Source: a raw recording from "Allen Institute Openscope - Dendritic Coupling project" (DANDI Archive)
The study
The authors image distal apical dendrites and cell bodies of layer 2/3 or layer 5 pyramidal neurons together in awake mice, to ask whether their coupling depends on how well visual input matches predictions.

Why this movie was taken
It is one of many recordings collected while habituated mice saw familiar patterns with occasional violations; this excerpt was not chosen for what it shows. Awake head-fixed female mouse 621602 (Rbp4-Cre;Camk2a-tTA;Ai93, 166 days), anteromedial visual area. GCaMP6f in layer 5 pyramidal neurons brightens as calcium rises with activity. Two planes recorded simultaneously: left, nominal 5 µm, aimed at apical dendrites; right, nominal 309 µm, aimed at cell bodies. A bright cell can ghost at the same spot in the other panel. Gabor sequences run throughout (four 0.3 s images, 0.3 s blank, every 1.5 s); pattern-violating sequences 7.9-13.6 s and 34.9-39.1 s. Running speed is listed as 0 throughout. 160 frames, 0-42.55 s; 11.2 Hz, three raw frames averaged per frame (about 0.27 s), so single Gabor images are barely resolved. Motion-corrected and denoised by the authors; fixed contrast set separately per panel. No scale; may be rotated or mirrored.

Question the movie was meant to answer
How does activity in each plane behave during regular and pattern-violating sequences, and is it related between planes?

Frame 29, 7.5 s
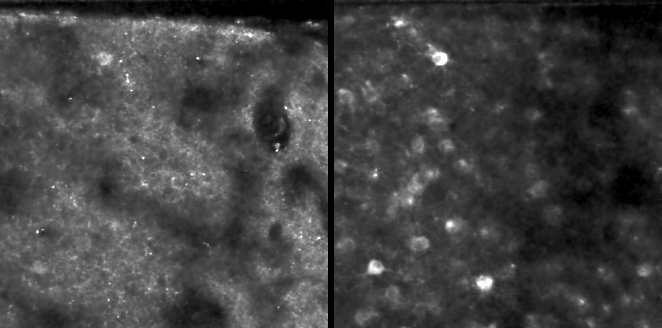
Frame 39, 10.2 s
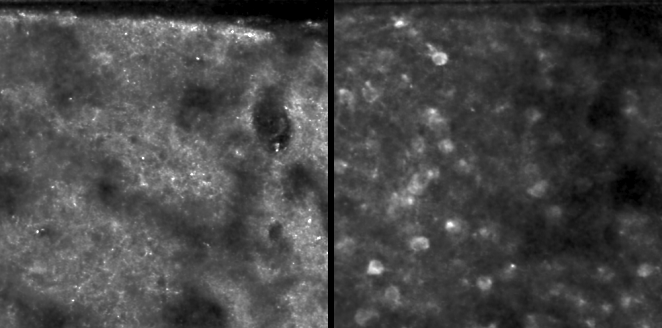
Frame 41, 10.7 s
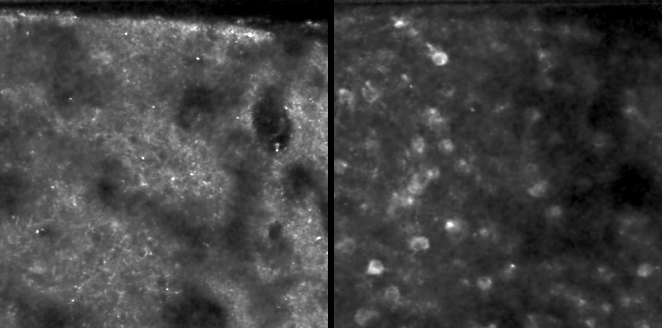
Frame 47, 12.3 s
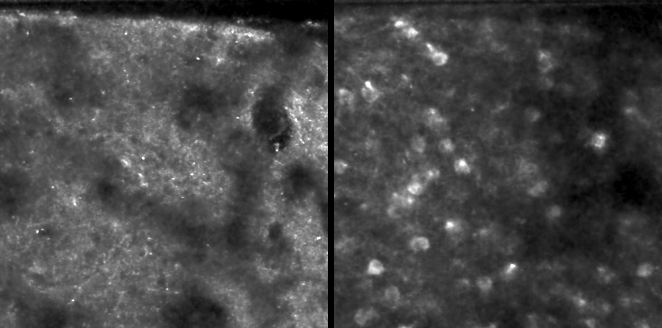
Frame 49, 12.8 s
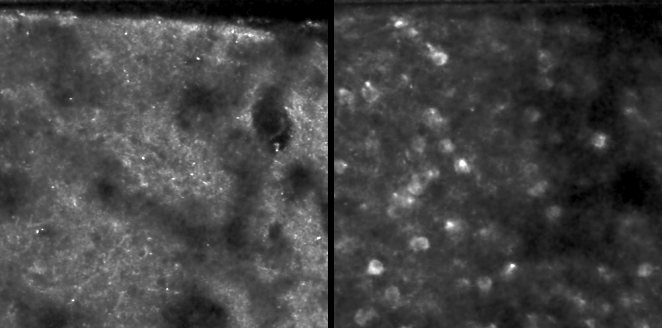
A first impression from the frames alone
One surface process seems to reactivate in place, twice near activity of the process-bearing deep cell. The frames show a thin vertical column of puncta lit at about 7.2-7.5 s, again faintly at 15.8-16.9 s, and as a clear short process at 39.9 s, at what looks like the same place. At 7.5 s the process-bearing soma below and slightly to the side is starting its largest event. At 39.9 s the bright process on that cell is about to flare (40.1-40.4 s). The site lies outside the soma outline, so a simple soma ghost does not explain it. A tuft lying roughly above its own soma is anatomically expected in layer 5. This is inference, and there is counter-evidence: no matching deep event was noted at 15.8-16.9 s, and the surface site was not noticed when the soma fired near 32 s. The notes treated the 7.5 s event as isolated, so this is a candidate for a partly coupled tuft and soma.

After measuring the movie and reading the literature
Surface process reactivates; link below unproven
A short thin process near the brain surface lit up at the same spot four times in 43 seconds, but only one of the four clearly matched a flash of the bright nerve cell below it, so a link between the two is not shown.

The tests that would settle the link, tracing the process in a z-stack and using the whole session, could not be run. This is a 42.6 s excerpt with four site events.

Layer 5 cells send an apical dendrite to a tuft in layer 1, so a surface process near an active deep soma could be its tuft. The first reader proposed this for a column of puncta beside one bright deep cell.

The process is real and reactivates in place in 4 of 4 main events: 7.5, 13.6 (missed by the reader), 16.6 and 39.6 s. Their patterns correlate at 0.58-0.82, and essentially no other surface position matches its rise in all four. Shifts stay within 0.2 px, and it lies outside the soma ghost. Averaging three frames and denoising can smear onset times, so order at 7.5 s is unreadable, but they would not readily create one repeating local pattern.

The soma link is not supported. One of 4 site events (7.8 s) has a clear soma transient. Two (13.6, 16.6 s) have none, also in a half-soma region facing away from the process. One (39 s) is ambiguous, with the soma already raised. Without the 7.8 s event the correlation falls from 0.31 to 0.13.

Some measurements go the other way. Correlations exceed circular shifts for the soma (p=0.04) and more so for the bright process (0.36, p=0.007), which survives removing the first event but drops to 0.17 without the last. Mean surface brightness also correlates (p=0.04), so shared state may contribute. The soma's unmatched events at 31.8 and 37.7 s are weak evidence, because many somatic events normally fade before the tuft (PMC6974354).

The premise of one process-bearing cell is doubtful: soma and process correlate at 0.17 here and -0.13 in the same deep field two days later. I infer two sources. The process also points away from the site.

In the five other movies recurring surface spots are common (5 of 5), and nearby site-soma pairs coincide in 6 of 246 against 72 of 5,202 distant ones (p=0.14). The exact site could not be found again.

The nearest opened paper, PMC6974354, reports that almost all tuft events appear in the soma, so soma-silent events count against parenthood. It also warns that GCaMP6f overestimates dendrite-to-soma attenuation, which weakens that argument.

A small deep bead tracks the site best (r=0.78), but it was found by search near the field edge and may share residual motion.

Best reading, about 75%: an ordinary recurrently active neurite of another cell, with one coincidence. Its identity is untested, and nothing new is established.

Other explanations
1. Partly coupled tuft of this soma: about 10%. For: 7.8 s coincidence, correlation p=0.04, raised soma at 38.8-39.3 s. Against: 2 of 4 site events without soma rise; r=0.13 without event 1.
2. Tuft of the neurite or cell seen as the 'bright process': about 10%. For: r=0.36, p=0.007; 0.42 without event 1; small 2.9 s co-rise. Against: no process rise at 13.6 or 16.6 s (-23 each), site +2 at the 12.3 s flare, site peak in the process trough at 39.6 s.
3. A third cell sampled at a small deep bead (x 53, y 26), a version of the main reading and not identified. For: r=0.78, above the maximum of all 137 shifts; 0.81 without event 1, 0.66 without event 3. Against: found by search, near the field edge, r=0.43 with residual deep vertical shift (the site itself 0.49); shared arousal possible.
4. Ghost, motion or denoising creating the site: about 5%. For: site and deep vertical shift correlate 0.49; the deep panel at the site position correlates weakly (0.27, p=0.11). Against: shifts are within 0.2 px, and the puncta lie outside the ghost and repeat without soma activity.

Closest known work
Nearest opened: PMC6974354, Francioni et al. 2019 (passages). Same: L5 tuft and soma calcium in awake mouse visual cortex, including partial loss of events between compartments. It reports almost all tuft events also in the soma, about 40% of somatic events lost towards the tuft, and under 3% branch-specific events. Differs: single identified V1 neurons, semi-simultaneous imaging; here AM and unknown cell identity. It also reports that GCaMP6f, the indicator used here, overestimates attenuation from dendrite to soma, which weakens my use of soma-silent events. Left as new: nothing established.

PMC10860604 (opened in passages): L5 dendrite and soma planes with Gabor violations, different neurons.

PMC10192216, PMC13537764, PMC13277889 and PMC6664352: search abstracts only, not opened.

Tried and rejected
- A check e2 comparison rejected: its baseline overlapped the 13.6 s event; redone in a check.
- A check undetrended correlations (p<0.01 for soma and process) not relied on: slow trends; detrended values and p from a check reported instead.
- Process leading by 3 frames (r=0.60) rejected: best of 17 lags and not seen in individual events.
- My first claim that near pairs coincide no more often than far pairs was too strong: 2.4% against 1.4%, p=0.14.
- Same-site test in rec_15983612: deep plane registers, surface does not.
- Lead or lag at 7.5 s not read: frames span 0.27 s, and the soma dips and its ghost ramps before the deep event, which looks like denoising spread.
- No amplitude-matched test of whether GCaMP6f could hide small soma events at 13.6 and 16.6 s was possible.

